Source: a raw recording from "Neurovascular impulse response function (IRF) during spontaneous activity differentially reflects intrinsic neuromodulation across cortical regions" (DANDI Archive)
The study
The authors image the dorsal cortex of awake, head-fixed mice by wide-field microscopy during spontaneous activity, and ask whether the coupling between neuronal activity and blood vessels depends on neuromodulation and arousal, and differs across cortical regions.

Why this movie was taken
It is one of many resting recordings, not chosen for what it shows, so it may be uneventful. Female Thy1-jRGECO1a mouse Thy1_207, no stimulus. One of two imaged hemispheres, front up, midline at left; single cells are not resolved. Four simultaneous panels of the same field, brighter meaning more, left to right: neuronal calcium (jRGECO1a), acetylcholine (GRAB-ACh), total hemoglobin change (blood volume), deoxyhemoglobin change. Each is a smoothed change from baseline with its own contrast; black is outside the brain mask. In panels 1-2, vessel outlines or dimming can be artefacts. Motion and bleaching were not further corrected. It runs 0 to 37.2 s, 187 frames about 0.2 s apart, each averaging two. Scale not recorded. Pupil diameter (run median 0.29 of eye diameter) is 0.29-0.35 until about 9 s, mostly 0.22-0.29 until about 33 s, then 0.33-0.34 before 0.28 at the end; whisking stays low (0.05-0.14, run maximum 1.00).

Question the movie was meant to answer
How do calcium, acetylcholine and hemoglobin signals vary over time and across the cortex, and how, if at all, are they related to each other and to pupil size?

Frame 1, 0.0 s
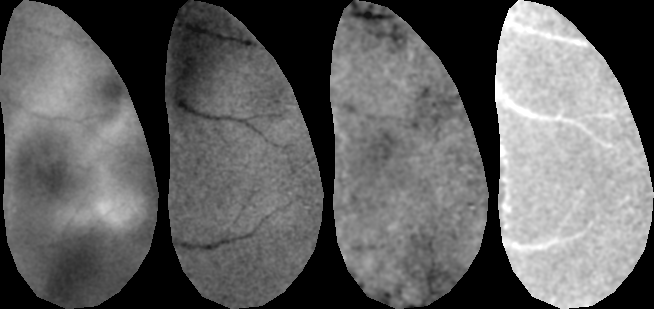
The dorsal cortex here works as a neurovascular system. Excitatory neurons carrying jRGECO1a report local activity, while basal forebrain axons release acetylcholine across the sheet, sensed by GRAB-ACh. Active neurons, interneurons and astrocytes relax arteriolar smooth muscle. In other work, blood volume rises about a second or two after activity, and inflow outpaces oxygen use, so deoxyhemoglobin falls. Acetylcholine, and noradrenaline, which is not measured here, may shift neuronal excitability and act on vessels too. The recording asks how these signals covary with pupil-indexed arousal.

The mouse is awake and still, with low whisking and a pupil at or above its run median. Cortical activity is already regional: calcium is highest in a posterolateral patch, probably lateral somatosensory or neighbouring association cortex, and lower in medial parietal and posterior territory. Acetylcholine is more even, but lower anteromedially; its dark vessel lines may be hemoglobin absorption. Blood volume is intermediate and only faintly patchy, with no clear counterpart to the calcium hotspot. Deoxyhemoglobin is raised across the tissue and most in large veins draining toward the midline, so blood leaving the cortex is relatively oxygen-poor, probably because inflow was low in the preceding seconds. One frame cannot establish that delay.

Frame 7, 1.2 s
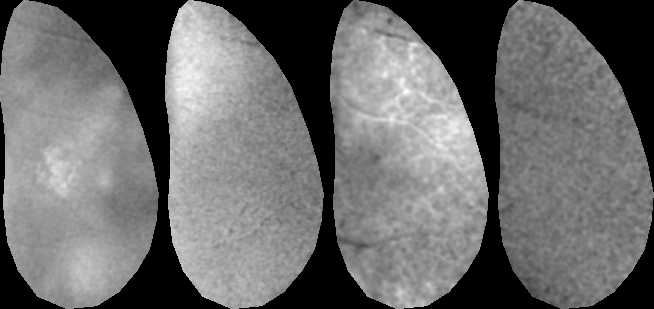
The cortex moves into a phase of higher inflow. Blood volume rises from about 0.4 s across anterior and lateral territory, picking out branching surface vessels, while medial parietal cortex lags. Only the finer branches are likely dilating arterioles, because the long medial vessel that also stands out at 1.2 s follows a vein. Deoxyhemoglobin falls everywhere. The veins lose their excess first in their lateral branches and last in the stems near the midline, as expected if better-oxygenated blood is washing downstream.

Neurons are active in brief regional bouts: lateral cortex peaks near 0.8 s, with a posterior patch, then fades as the formerly quiet medial parietal patch becomes active. The blood-volume rise starts before the lateral peak, so it probably answers earlier activity or arousal drive.

Acetylcholine climbs late and quickly, between 0.8 and 1.2 s, most strongly anteromedially where it had been lowest, suggesting basal forebrain release. It cannot have started the vascular change. Its dark vessel lines fade with venous deoxyhemoglobin, supporting the absorption reading.

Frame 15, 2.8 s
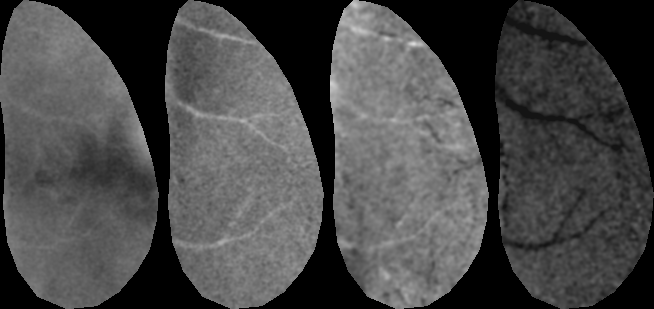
The inflow surge crests and recedes while its oxygen-rich blood reaches the veins. Blood volume spreads into lagging medial parietal cortex and is high nearly everywhere from 1.4 to 2.0 s, then declines. Deoxyhemoglobin bottoms near 2.4-2.6 s, and the large veins switch from excess to deficit, the expected washout when supply exceeds oxygen use. By 2.8 s, fine lateral branches have lost volume while veins retain some, consistent with arterioles recoiling first.

Neurons stay patchy: medial parietal cortex flares again at 1.8 s, an anterolateral focus is strong at 1.6 and 2.2 s, then activity sinks across central and lateral cortex. Medial parietal volume catches up with the rest of the cortex by 2.0 s, about a second after that area became active at 1.2 s, which suits local coupling on top of the shared surge. The later medial flare and the anterolateral focus have no matching rise by 2.8 s.

Anteromedial acetylcholine falls below its surroundings by 2.6 s, probably as release wanes and transmitter is cleared. Its brightening vessel lines mirror venous deoxyhemoglobin, so they reflect reduced absorption. The pupil stays relatively large throughout, so it does not follow these second-scale swings.

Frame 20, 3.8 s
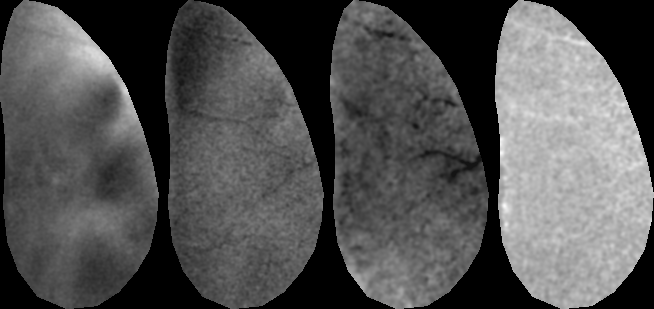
The vessels swing from oversupply to undersupply within about a second. Blood volume falls across most of the cortex, and fine lateral branches, probably arterioles, stand out as low from 3.2 s, consistent with constriction; paired dark-bright edges on some vessels suggest slight movement. Deoxyhemoglobin rises nearly uniformly as oxygen use outpaces inflow. Venous deficit disappears first in lateral branches and last near the midline, then becomes slight excess by 3.8 s, as expected if oxygen-poorer blood is draining downstream.

Neurons do not share this uniform swing. Activity flares posterolaterally at 3.2 s and in medial parietal cortex at 3.4 s, while lateral cortex falls quiet; an anterolateral bout then builds. The earlier medial and anterolateral foci still have no local blood-volume rise, so a widespread vascular drive, possibly noradrenergic or systemic, probably dominates here.

Acetylcholine sinks further anteromedially and dims more widely by 3.8 s, though the pupil remains relatively large. Its vessel lines darken again as deoxyhemoglobin returns.

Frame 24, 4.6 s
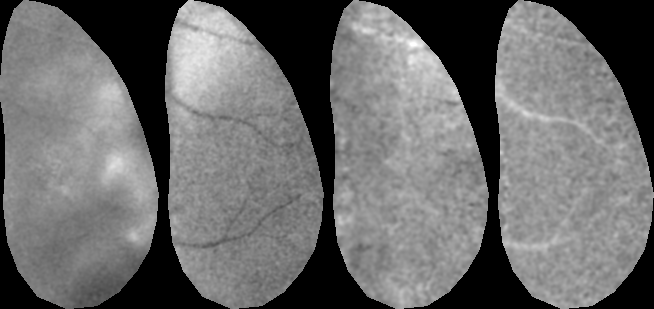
The vessels turn back toward supply, beginning a second swing about four seconds after the first. Blood volume, lowest near 3.4-3.6 s, is just starting to recover at 4.0 s and gains most from 4.4 s, strongest in anterolateral cortex; the low lateral branches refill by 4.6 s, consistent with arterioles relaxing. Deoxyhemoglobin peaks in tissue and veins near 4.2 s, then falls. The large veins keep some excess, probably because oxygen-poor blood is still clearing. Paired vessel edges around 4.2 s suggest slight movement.

Neurons hand activity off between regions: the anterolateral bout ends, medial parietal cortex flares strongly at 4.0 s, a posterior patch follows at 4.2 s, then lateral foci light up. The anterolateral volume gain trails that region's bout by under a second, so it may be partly local. Medial parietal volume is recovering too, but no faster than elsewhere, so its flare has no separable local response yet.

Acetylcholine jumps widely between 3.8 and 4.0 s, together with the medial parietal flare, then persists mainly anteromedially. Most of the volume rise follows this jump, but the turn itself had already begun, so acetylcholine need not have triggered it.

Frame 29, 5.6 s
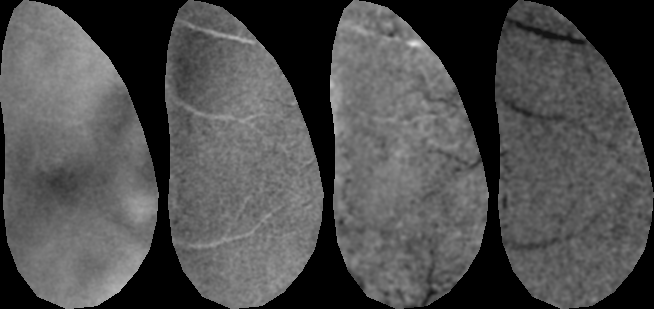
The second inflow surge crests and begins to recede, repeating the first about 3.5 s later. Blood volume is high almost everywhere from 5.0 to 5.4 s, then falls by 5.6 s, leaving fine lateral and posterior branches, probably arterioles, low. Deoxyhemoglobin drops quickly to a trough near 5.2 s. The anterior vein turns to deep deficit first and the posterior vein last, consistent with refilling having started anterolaterally. Paired vessel edges at 5.0-5.4 s suggest movement, so vessel-calibre readings there are unsafe. Two crests this close are faster than the roughly 0.1 Hz vasomotion known from mouse cortex.

Neuronal activity shifts from lateral foci to the far lateral margin by 5.2 s, then posteriorly, while medial parietal cortex falls quiet. Volume there had risen about a second after its 4.0 s flare, but so had volume everywhere, so local coupling is unproven.

Anteromedial acetylcholine falls below its surroundings by 5.4 s while anterior calcium stays moderate, so acetylcholine and activity part ways.

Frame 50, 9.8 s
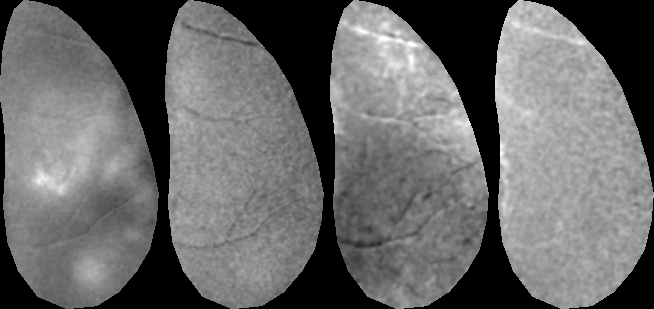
The vessels stop swinging as one sheet and split by region, after a burst shared by neurons and cholinergic axons. Medial parietal neurons flare at 6.0 s and acetylcholine surges across the field by 6.2 s, strongest anteromedially; weaker pulses follow near 7.8 and 9.6 s, the latter again with a medial parietal flare. Acetylcholine therefore tends to rise with this patch of cortex. Blood volume is low at 6.0-6.4 s and again near 7.8 s, and deoxyhemoglobin is high at 6.4 and 8.0 s; no cortex-wide surge like the first two follows. By 9.8 s, blood volume rises in anterior and anterolateral cortex but stays low in medial parietal and posterior territory.

That split resembles earlier neuronal activity: lateral and anterior neurons fire at 8.6-9.2 s, with medial parietal cortex very quiet at 9.2 s. This is the clearest match so far, and the lag of roughly 0.6 s or more suits early local neurovascular coupling, though one event cannot prove it. Deoxyhemoglobin remains raised, most in the anterior vein, so washout has not visibly followed. By 9.4-9.8 s activity has flipped to medial parietal and posterior patches, with no volume rise there yet. Paired vessel edges and one-frame dips at 6.0 and 9.6 s suggest movement, making calibre readings unsafe.

Acetylcholine is low during the anterior bout, deepest anteromedially at 9.2 s, so it did not rise with that firing.

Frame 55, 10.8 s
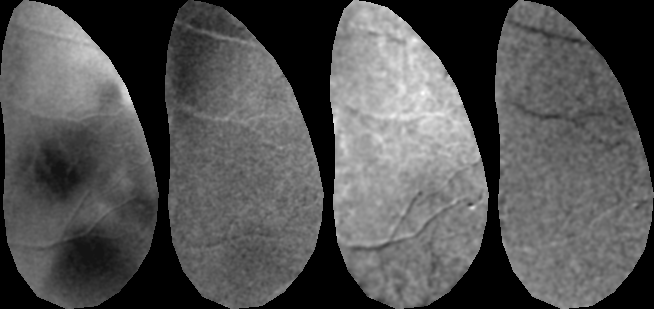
Inflow that began anteriorly now reaches most of the hemisphere, and its oxygen-rich blood arrives in the veins. Blood volume crests along anterolateral branches at 10.4 s, rises in medial parietal cortex from 10.2 s, and is more even by 10.8 s. Deoxyhemoglobin falls first anteriorly, and the anterior veins flip to deficit while the posterior vein still holds excess at 10.4 s. This is the washout missing at 9.8 s. Paired edges on posterior vessels suggest movement.

Medial parietal and posterior neurons peak together at 10.0 s, then fall into deep quiet by 10.8 s as anterior activity rises. Blood volume has no matching dark patches, so this probably reflects synchronized neuronal silence rather than absorption. Medial parietal volume, half a micromolar below the rest of the cortex at 10.0 s, passes the average by 10.8 s while posterior volume stays low. That gain about 0.8 s after its flare suits local coupling there, although the spreading surge may contribute.

Anteromedial acetylcholine sinks as anterior calcium rises, again separating the two. It is still low at 10.8 s, when anterior blood volume is no longer rising, so absorption alone is unlikely.

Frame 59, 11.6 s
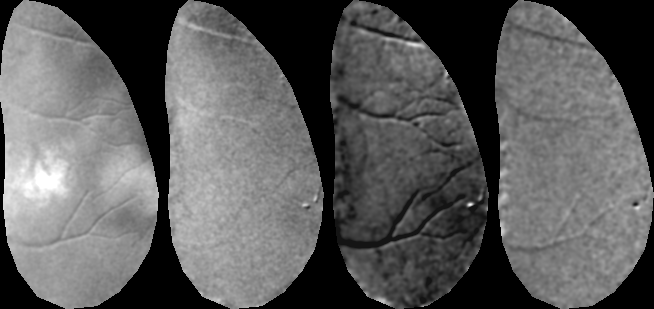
The vessels drop from the crest into mild undersupply within about 0.6 s, while neurons go from quiet to firing. Blood volume holds anteriorly at 11.0 s, then is below baseline nearly everywhere by 11.2-11.4 s. Deoxyhemoglobin edges up only slightly, so the lost blood is probably mostly oxygenated, as expected if arterioles narrow. The far deeper drop at 11.6 s arrives in a single frame, with paired edges along every large vessel and almost no change in deoxyhemoglobin, so most of it is probably movement.

Neuronal quiet spreads at 11.0 s, sparing a small lateral focus. Posterior and anterolateral neurons then fire at 11.2 s, and medial parietal cortex flares at 11.6 s. This rebound, moving between regions, resembles alternating silent and active network states. Volume falls regardless of it; any local response may simply be too recent to show.

Anteromedial acetylcholine stays low until 11.4 s, then recovers widely by 11.6 s, in the same frame as the medial parietal flare. New release is probable, although movement in that frame could inflate the jump. It follows the start of the volume fall, so it cannot have triggered it.

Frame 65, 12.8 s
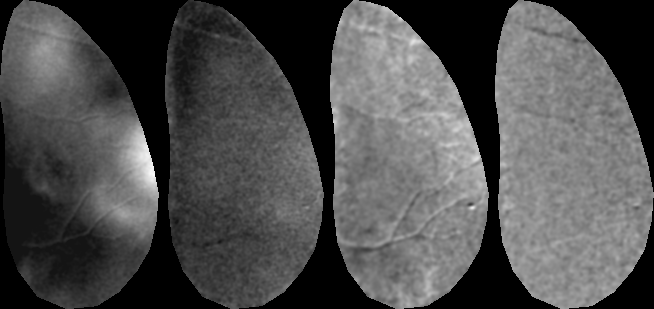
The vessels refill gradually, and the pattern partly follows the neurons. The rebound at 11.8 s is abrupt, as are the rise in deoxyhemoglobin and the anterior vein's flip in the same frame, so movement probably shapes all three. The steadier filling runs to about 12.2 s, in anterior and posteromedial cortex first and laterally last. Fine anterolateral and posterior branches, probably dilating arterioles, then stand out. Deoxyhemoglobin is highest around 11.8-12.0 s, then falls; the anterior vein regains a deficit while the posterior vein's excess is only fading by 12.8 s, again an anterior-first washout.

The medial parietal flare collapses by 11.8 s. Lateral neurons fire at 12.0 s and again, focally, at the margin from 12.4 s alongside an anterior focus, while posterior and posteromedial cortex fall deeply silent by 12.8 s. Lateral filling after the first bout suits local coupling, but medial parietal volume stays lower than its surroundings 1.2 s after its flare.

Acetylcholine falls steadily, deepest anteromedially from 12.4 s, as volume rises. Absorption may contribute, but no focal volume gain matches that dip, so waning release is likely.

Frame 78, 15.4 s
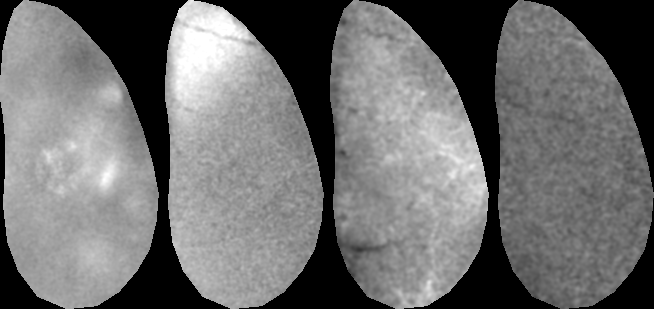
The cortex shifts from large, alternating regional bouts to finer, more even activity as acetylcholine surges. Lateral-margin neurons fire at 13.0-13.2 s, fall quiet as posterior cortex fires at 13.6 s, then fire again at 14.0 s; medial parietal neurons flare at 14.4 s. By 14.6-15.0 s these contrasts flatten, leaving a weak lateral focus; at 15.4 s small foci appear in medial parietal and lateral cortex.

Anteromedial acetylcholine stays at its floor from 13.6 to 14.2 s, recovers by 14.6 s, leaps within one frame at 14.8 s and peaks again at 15.4 s. The flattening starts a fraction of a second before the leap. In other work, cholinergic input desynchronizes cortex (PMC3540901), so acetylcholine may help sustain the even state rather than begin it. Release is likely, since higher blood volume should dim the sensor. The pupil remains in its smaller phase.

Blood volume dips around 13.2-13.6 s everywhere except the lateral margin, which keeps an excess through both of its bouts, and the rest fills by 15.0 s. Lateral filling beside lateral firing suits neurovascular coupling, and it precedes the acetylcholine surge. Deoxyhemoglobin drops abruptly between 15.0 and 15.2 s as the anterior vein's brief excess clears, consistent with renewed oversupply. Paired vessel edges at 13.2-14.0 s make calibre readings unsafe.

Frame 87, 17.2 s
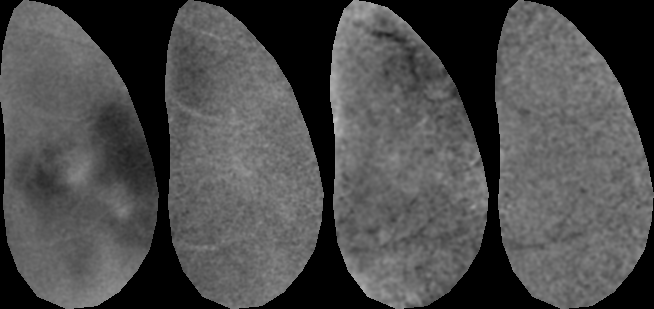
The cortex loses its acetylcholine surge and, within about half a second, returns to large regional contrasts. Anteromedial acetylcholine fades unevenly from 15.6 s and drops below its surroundings by 17.2 s. Small neuronal foci persist until about 16.4 s, then anterolateral and lateral-margin bouts build by 16.8 s. By 17.2 s lateral and medial parietal neurons are deeply quiet, with modest activity between them. This order supports the suggestion that acetylcholine was restraining synchronized silence, but one episode cannot prove it. Blood volume is falling, so added absorption cannot explain the quiet.

The vessels crest meanwhile: volume is high nearly everywhere from 15.6 to 16.4 s, and large veins reach their deepest deoxyhemoglobin deficit at 16.4-16.6 s, the expected washout. Paired edges at 15.6-16.0 s suggest movement. The crest follows acetylcholine's climb but is not confined anteromedially, favouring a broader drive. Volume then falls first anterolaterally, despite the bout there, probably as arterioles narrow; deoxyhemoglobin recovers, with the posterior vein again last.

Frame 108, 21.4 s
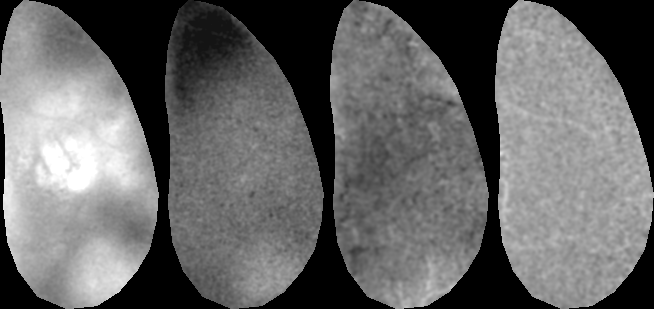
The cortex again flattens its neuronal contrasts as acetylcholine peaks, then returns to large bouts as it drains. Anteromedial acetylcholine jumps between 18.0 and 18.6 s with blood volume still low, so release is likely; its dark vessel lines still mark deoxyhemoglobin. The deep anterolateral quiet of 18.0 s eases, leaving a lateral focus. By 19.2 s acetylcholine has fallen and quiet patches reappear. By 21.4 s anterior acetylcholine is at its lowest here, while central and medial parietal neurons fire in the interval's largest burst, with anterior, lateral and posterior cortex joining. This second episode suits cholinergic limitation of silences, but it does not show acetylcholine holding bursts down.

Blood volume is low at 18.0-18.6 s, with excess deoxyhemoglobin in the veins, then crests near 19.0 s, about half a second after the acetylcholine peak, as deoxyhemoglobin falls. The vessels then look more local: posterolateral firing at 19.6-20.0 s precedes filling of a posterior branch at 20.8 s, and medial parietal quiet precedes lower volume there by 21.4 s. Such lags suit neurovascular coupling; the new burst has no volume response yet.

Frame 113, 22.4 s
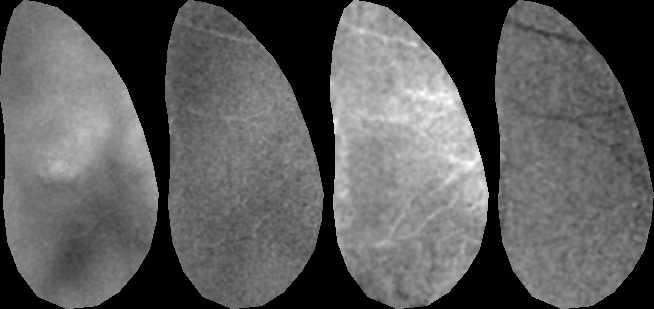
The cortex ends its large burst as acetylcholine pulses, then starts another inflow surge. Central and medial parietal neurons, already bursting at 21.4 s, still fire hard at 21.6 s, when acetylcholine leaps from its low to high values, most strongly anteromedially. The burst therefore comes first and may help recruit the release, or both may answer one arousal or movement signal. It collapses by 21.8 s, leaving small anterolateral, lateral-margin and posterior foci. Acetylcholine drains within a second; medial parietal neurons re-flare weakly at 22.2 s and posterior neurons fall quiet by 22.4 s. A restraining action of acetylcholine is possible, though the burst may have ended by itself.

Blood volume rises abruptly at 22.0 s, about 0.6 s after the burst began, filling fine anterior and lateral branches, probably arterioles. Medial parietal tissue starts lower and stays comparatively low, but it gains about 1.2 µM within a second, as much as the cortex as a whole. Because the burst was also widespread, this rise fits neurovascular coupling as well as a shared drive, and the movie cannot separate them. Deoxyhemoglobin falls, and the anterior vein is in deficit by 22.4 s, again first. Paired edges and reversing vessel contrast at 21.6-21.8 s suggest movement.

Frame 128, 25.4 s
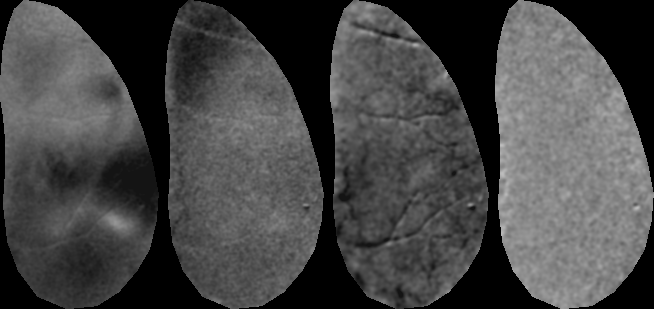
The vessels complete another cycle of undersupply, partial refilling and undersupply. Blood volume falls from 22.8 s to a low around 23.4-23.8 s, recovers to a modest crest near 24.2 s, hovers at baseline until 24.8 s, then drops steeply by 25.4 s; deoxyhemoglobin is low at 22.8 and 24.8 s and raised with each low. Cycles of about two seconds are fast for vasomotion, so a systemic drive may contribute. A single-frame dip at 23.8 s, with paired vessel edges, is probably movement.

Posterior and lateral neurons burst at 23.4 s, and posterior branches and tissue fill first, from 23.6 s. A response after 0.2-0.6 s is quick for local coupling, so the match is suggestive only, and lateral cortex fills almost as much by 24.2 s.

Medial parietal neurons, quiet until then, flare at 23.8 s in the interval's strongest burst, in the same frame as a wide acetylcholine surge that is strongest anteromedially. Medial parietal volume rises with the rest by 24.2 s but stays lower. Neuronal contrasts flatten at 24.0 s, and acetylcholine drains by 24.8 s as lateral and medial parietal silence returns, so silence again goes with low acetylcholine. Lateral silence deepens at 25.4 s despite low blood volume, so absorption cannot explain it, while neighbouring posterolateral neurons fire focally.

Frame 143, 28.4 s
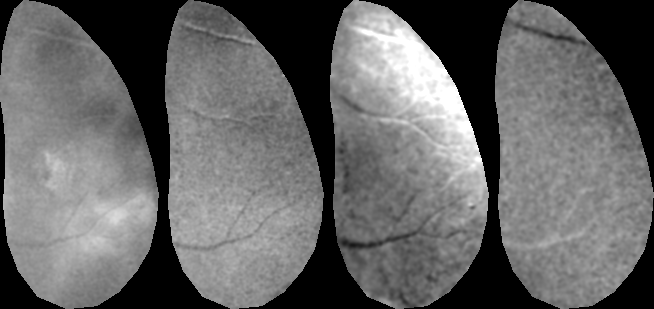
The cortex now shows its clearest local neurovascular coupling. An acetylcholine pulse at 25.8 s, strongest anteromedially, opens the interval as the deep silences lift and a medial parietal rise peaks at 26.0 s. Neuronal firing then moves between regions: lateral-margin neurons break their silence at 26.0-26.2 s, anterior and anterolateral neurons build from 26.8 s to a large burst at 27.4 s, when posterior cortex falls silent after a brief flare, then activity passes to lateral cortex by 28.0 s and to posterolateral and medial parietal foci by 28.4 s.

Blood volume climbs from its 25.6 s low to a brief crest near 26.6 s and sags again, then rises steeply in anterior and anterolateral cortex by 28.0 s and spreads down the lateral margin by 28.4 s, as arterioles there probably dilate. It stays low posteriorly and in medial parietal cortex. The regional lag of about a second argues against a purely systemic drive. The anterior vein turns to deep deoxyhemoglobin deficit while the posterior vein keeps excess, so washout is regional too. Paired vessel edges at 28.0 s suggest movement.

Anteromedial acetylcholine stays low through the anterior burst, so that burst did not need it, then recovers widely by 28.4 s, despite high anterior blood volume, as neuronal contrasts flatten.

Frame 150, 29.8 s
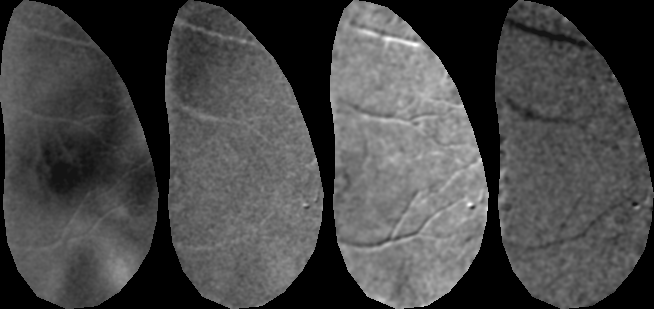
The inflow surge spreads from anterior cortex to the rest of the hemisphere, then recedes. Medial parietal and posterior cortex fill by 28.8 s and posterior branches are full by 29.2 s, while the anterolateral margin keeps its excess longest. This follows the neuronal sequence, since medial parietal and posterolateral neurons fired at 28.4 s and a posterior focus at 28.6 s. However, most of the medial and posterior gain arrives in a single frame at 28.8 s, too fast for local coupling; a spreading vascular drive may contribute, and the sudden reversal of the posterior vein's signal then suggests movement exaggerates it. Deoxyhemoglobin falls throughout, and the posterior vein's excess becomes a slight deficit last, completing the washout. By 29.8 s volume has dropped.

Acetylcholine pulses anteromedially at 28.6 s, alongside a small medial parietal flare, and is below its surroundings there by 29.4 s. Neuronal activity shrinks to small foci by 28.8-29.2 s, then lateral neurons fire at 29.4 s and central and medial parietal neurons fall deeply silent by 29.8 s. Falling blood volume rules out absorption as the main cause. Silence again returns with low acetylcholine; the lateral firing has no volume response yet.

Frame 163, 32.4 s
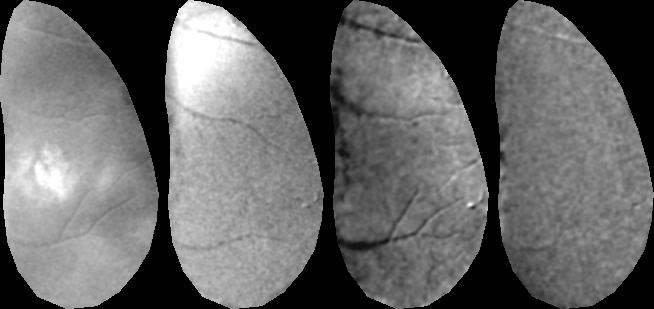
The cortex ends a run of shifting silences and bouts with a strong anteromedial acetylcholine surge, which stays low until 31.8 s, recovers by 32.0 s, leaps at 32.2 s and is higher still at 32.4 s. Low hemoglobin absorption cannot be the main cause, because medial parietal cortex has less blood volume but brightens far less. The surge precedes the pupil enlargement logged after about 33 s, so it may mark an arousal shift.

Neuronal silence moves from medial parietal to lateral cortex by 30.2 s, anterolateral neurons fire from 30.6 s and peak at 31.2 s, and medial parietal neurons burst strongly at 32.4 s. Here acetylcholine rises one frame before that burst, whereas at 21.4-21.6 s it followed one. "Cholinergic restraint" is therefore too simple: acetylcholine and medial parietal firing may be recruited together at transitions out of silence.

Blood volume bottoms near 30.6 s and deoxyhemoglobin peaks at 31.2-31.6 s. Anterolateral cortex then refills most while medial parietal cortex, largely quiet, stays low, again suiting local neurovascular coupling. The abrupt darkening of veins and midline at 32.4 s may partly be movement.

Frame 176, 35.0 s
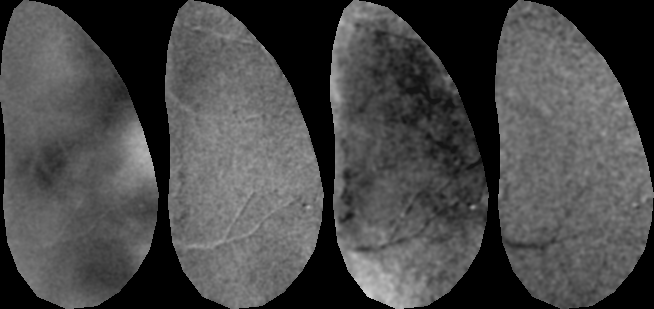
The cortex passes through its longest cholinergic episode alongside a broad inflow surge. Anteromedial acetylcholine stays high through 33.2 s, dips at 33.4-33.6 s, pulses again at 33.8-34.0 s, fades by 34.6 s and is below its surroundings by 35.0 s; its persistence as the pupil enlarges supports an arousal shift. Neurons follow the same two steps. Medial parietal firing wanes by 33.6 s while posteromedial neurons burst from 33.0 s, then medial parietal cortex bursts again at 33.8-34.0 s, with central, lateral and posterior cortex joining in the strongest hemisphere-wide activity of the recording so far. Deep medial parietal, anterolateral and posterior silence returns only at 35.0 s, so high acetylcholine goes with a lack of silences, not a lack of bursts.

Blood volume is up everywhere by 32.8 s, 0.4-0.6 s after the acetylcholine leap and the 32.4 s burst, with no medial parietal preference, favouring a shared drive. The veins' reversal supports movement at 32.4 s. Posterior cortex then fills most by 34.2 s, about a second after its burst, and its medial part stays full at 35.0 s as anterolateral volume collapses, which suits local neurovascular coupling. Deoxyhemoglobin bottoms near 33.6 s and stays low until 34.6 s; tissue recovers by 35.0 s while the posterior vein keeps a deficit, as expected from delayed washout.

